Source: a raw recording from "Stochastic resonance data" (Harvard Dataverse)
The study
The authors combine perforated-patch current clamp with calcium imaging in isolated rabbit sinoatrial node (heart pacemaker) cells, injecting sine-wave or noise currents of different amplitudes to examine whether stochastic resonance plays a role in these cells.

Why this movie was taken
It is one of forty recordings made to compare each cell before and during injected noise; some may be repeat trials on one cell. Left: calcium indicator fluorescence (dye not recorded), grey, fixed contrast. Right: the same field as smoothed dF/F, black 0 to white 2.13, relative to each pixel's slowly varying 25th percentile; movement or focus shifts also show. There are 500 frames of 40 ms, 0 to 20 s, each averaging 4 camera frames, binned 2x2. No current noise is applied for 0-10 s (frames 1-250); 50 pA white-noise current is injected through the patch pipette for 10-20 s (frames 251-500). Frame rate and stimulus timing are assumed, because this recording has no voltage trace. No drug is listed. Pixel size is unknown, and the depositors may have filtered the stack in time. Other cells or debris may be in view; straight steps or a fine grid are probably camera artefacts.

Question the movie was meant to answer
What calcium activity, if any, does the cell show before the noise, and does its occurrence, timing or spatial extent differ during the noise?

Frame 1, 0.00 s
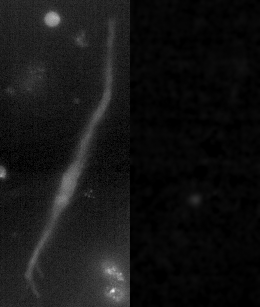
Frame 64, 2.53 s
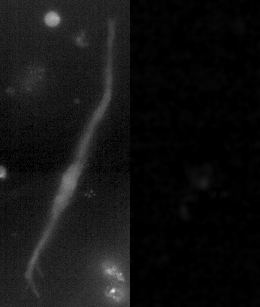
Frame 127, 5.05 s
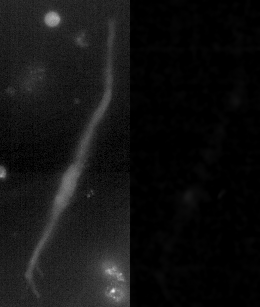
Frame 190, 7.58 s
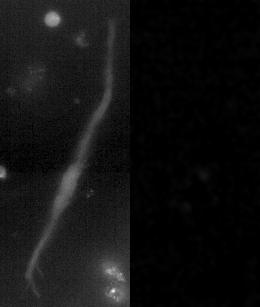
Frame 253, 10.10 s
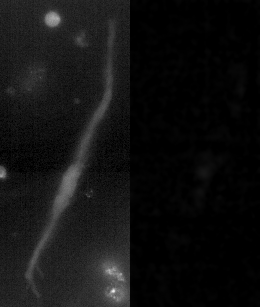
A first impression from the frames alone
Local release changes from weak foci to strong propagating waves only after the first transient. Seen: for 10 s, and for the first 0.6 s of nominal noise, local releases are weak and do not travel visibly. After the first transient, local releases become strong, sharp-edged and extend into neighbouring regions (11.7-11.9, 12.63-12.79, 13.4-13.8 and 14.19-14.35 s). Established: calcium entry during action potentials can load the sarcoplasmic reticulum, and loaded stores favour waves. Inference: noise may have needed to trigger only the first beat, after which calcium loading made the cell partly self-sustaining. This differs from noise helping at each threshold crossing and matters for a stochastic resonance reading.

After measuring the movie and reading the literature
Strong calcium waves briefly outlast noise-driven heart-cell beats
In one resting pacemaker cell, weak calcium flickers gave way to strong spreading waves after injected noise set off whole-cell calcium signals, and in one other cell similar waves outlasted the noise by a few seconds, but three further recordings did not repeat this clearly or spoke against a single beat being enough.

The tests that would decide the mechanism, store load and voltage, are unavailable, and recording 587 has no noise-free period after stimulation. What can be seen is a change in release behaviour. For ten seconds this quiet rabbit pacemaker cell shows only small local releases, at most 0.39 dF/F. After its first whole-cell transient at 10.6 s, releases in the following gaps reach 2.6-3.3, while an off-cell strip stays at 0.10-0.15. At 11.7-11.9 s two foci expand until the next whole-cell rise.

The original description needs correction. Some early releases do spread faintly, and a diffuse rise of about 13% appears near nominal noise onset. The strong state is also unstable: three events more than 2 s after a beat are 0.37-1.31, against 2.40-3.35 for seven sooner ones. That grouping is post hoc, and the rank correlation is not significant (p 0.21, n=10).

Recording 577 supplies the one available noise-off test. It has no detected local release in ten seconds of rest or the first 0.45 s of noise. After 17 full-size transients and the end of noise, spreading waves peak at 1.6 and 1.0 within 1.5 s, with a weaker one near 0.44 at 23.75 s, then fade. Ongoing noise is therefore unnecessary for strong waves in that cell. A short memory carried by the cell is the best explanation; calcium loading is inferred, and previous work found similar store content in dormant and firing guinea-pig cells.

The wider record is mixed. Of five other recordings, one repeats the pattern, 609 is partial, and 614 is uninformative. 590 shows isolated transients without strong waves between them. In 588, noise raises events from 2 in 9.4 s to 21 in 8.4 s before any whole-cell transient, so direct noise amplification also operates, as the authors argue. Thus the claim that one beat suffices, or that the cell then sustains itself, is not supported: in 577 beating did not persist.

Frame averaging blurs fast fronts, and any depositor filtering could hide weak early events. The left-panel, fixed-baseline measurement and off-cell controls make it unlikely that processing created the large contrast.

The nearest paper is the source preprint (PMC13174630), which already reports larger releases under noise and firing that outlasts stimulation in some dormant cells, and suggests store loading as short-term memory. Its text as read does not split releases at the first beat or describe fading post-noise waves; its supplementary figures were not seen. What remains is a modest image-level extension from two recordings. Splitting all forty at the first transient, with a caffeine pulse, would test it.

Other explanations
1. Noise itself enlarges local release, without a prior beat, through subthreshold calcium entry. For: in 588, events above 0.12 rose from 2 in 9.4 s to 21 in 8.4 s of noise before its first whole-cell transient, peak 0.15 to 0.29, off-cell at most 0.04; small global rise near nominal noise onset in 587; the source reports larger LCRs under noise. Against as sole cause: 577 waves after noise off. The 588 rises are small and often cell-wide. Main cause in 587: about 0.3, because only about 0.5 s of nominal noise precedes its first transient.
2. Kinase or cyclase memory rather than store load. Listed by the source as an alternative. Not separable here; about 0.15-0.2.
3. Partial or failed action potentials. For: simultaneous foci at 18.1 s and diffuse components at 16.5 and 17.4 s in 587. Against: spread in both directions at 11.7 s (587) and 20.4-20.6 s (577). Contributory; untested without voltage.
4. Processing, motion or display. dF/F scaling cannot explain it because I used the left panel with a fixed baseline. Frame averaging (4-5 camera frames) blurs fronts and could make fast spread look simultaneous or hide brief foci; a depositor's temporal or PCA-type filter could suppress weak pre-noise events. Neither would create the 8-fold or larger difference, but both limit claims about early events. Below 0.05 as whole explanation. The movies are whole recordings, not excerpts.

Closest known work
Nearest: PMC13174630 (opened). Same: same dataset, noise enlarges LCRs, and a post-stimulation firing memory is tentatively ascribed to SR loading. Left as new: an image-level description of strong local waves fading after noise off without lasting beats (1 recording), and the before/after-first-transient contrast (587).
PMC8063038 (opened passages): dormant guinea-pig SAN cells have small disorganised LCRs that enlarge and synchronise during beta-adrenergic awakening; says absence of AP-induced Ca influx weakens LCRs, but SR content is comparable in dormant and firing cells. Differs: drug rather than noise.
PMC3695077 (opened passages): rabbit SAN cell LCRs grow through diastole; refilling that depends on I_CaL influx is invoked. Differs: spontaneously beating cells.
PMC3911966 and PMC6062622 (not opened, search openings only): spontaneous release in working cardiac muscle.

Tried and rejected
A fixed front threshold failed where the previous transient had not decayed (13.3 and 19.6 s), so rise above a running minimum was used. A 4-SD detector with a size cut returned only three pre-noise events. Extra off-cell controls were run for 588, 590 and 577: at most 0.04, 0.06 and 0.11. A test of wave size against time since the last beat in 587 was not significant (rho -0.43, p 0.21, n=10). The whole-field trace of 590 contains about 1 Hz plateaus, probably from a bright neighbour; on-cell kymographs remove them. 588 drift was removed with a running percentile; the 609 step near 7.5 s was avoided. Searches for post-pacing waves or refilling found no direct precedent, but coverage is limited to openly licensed PMC. Not runnable: caffeine, voltage, stopping noise after one beat, and the remaining 34 of 40 recordings.

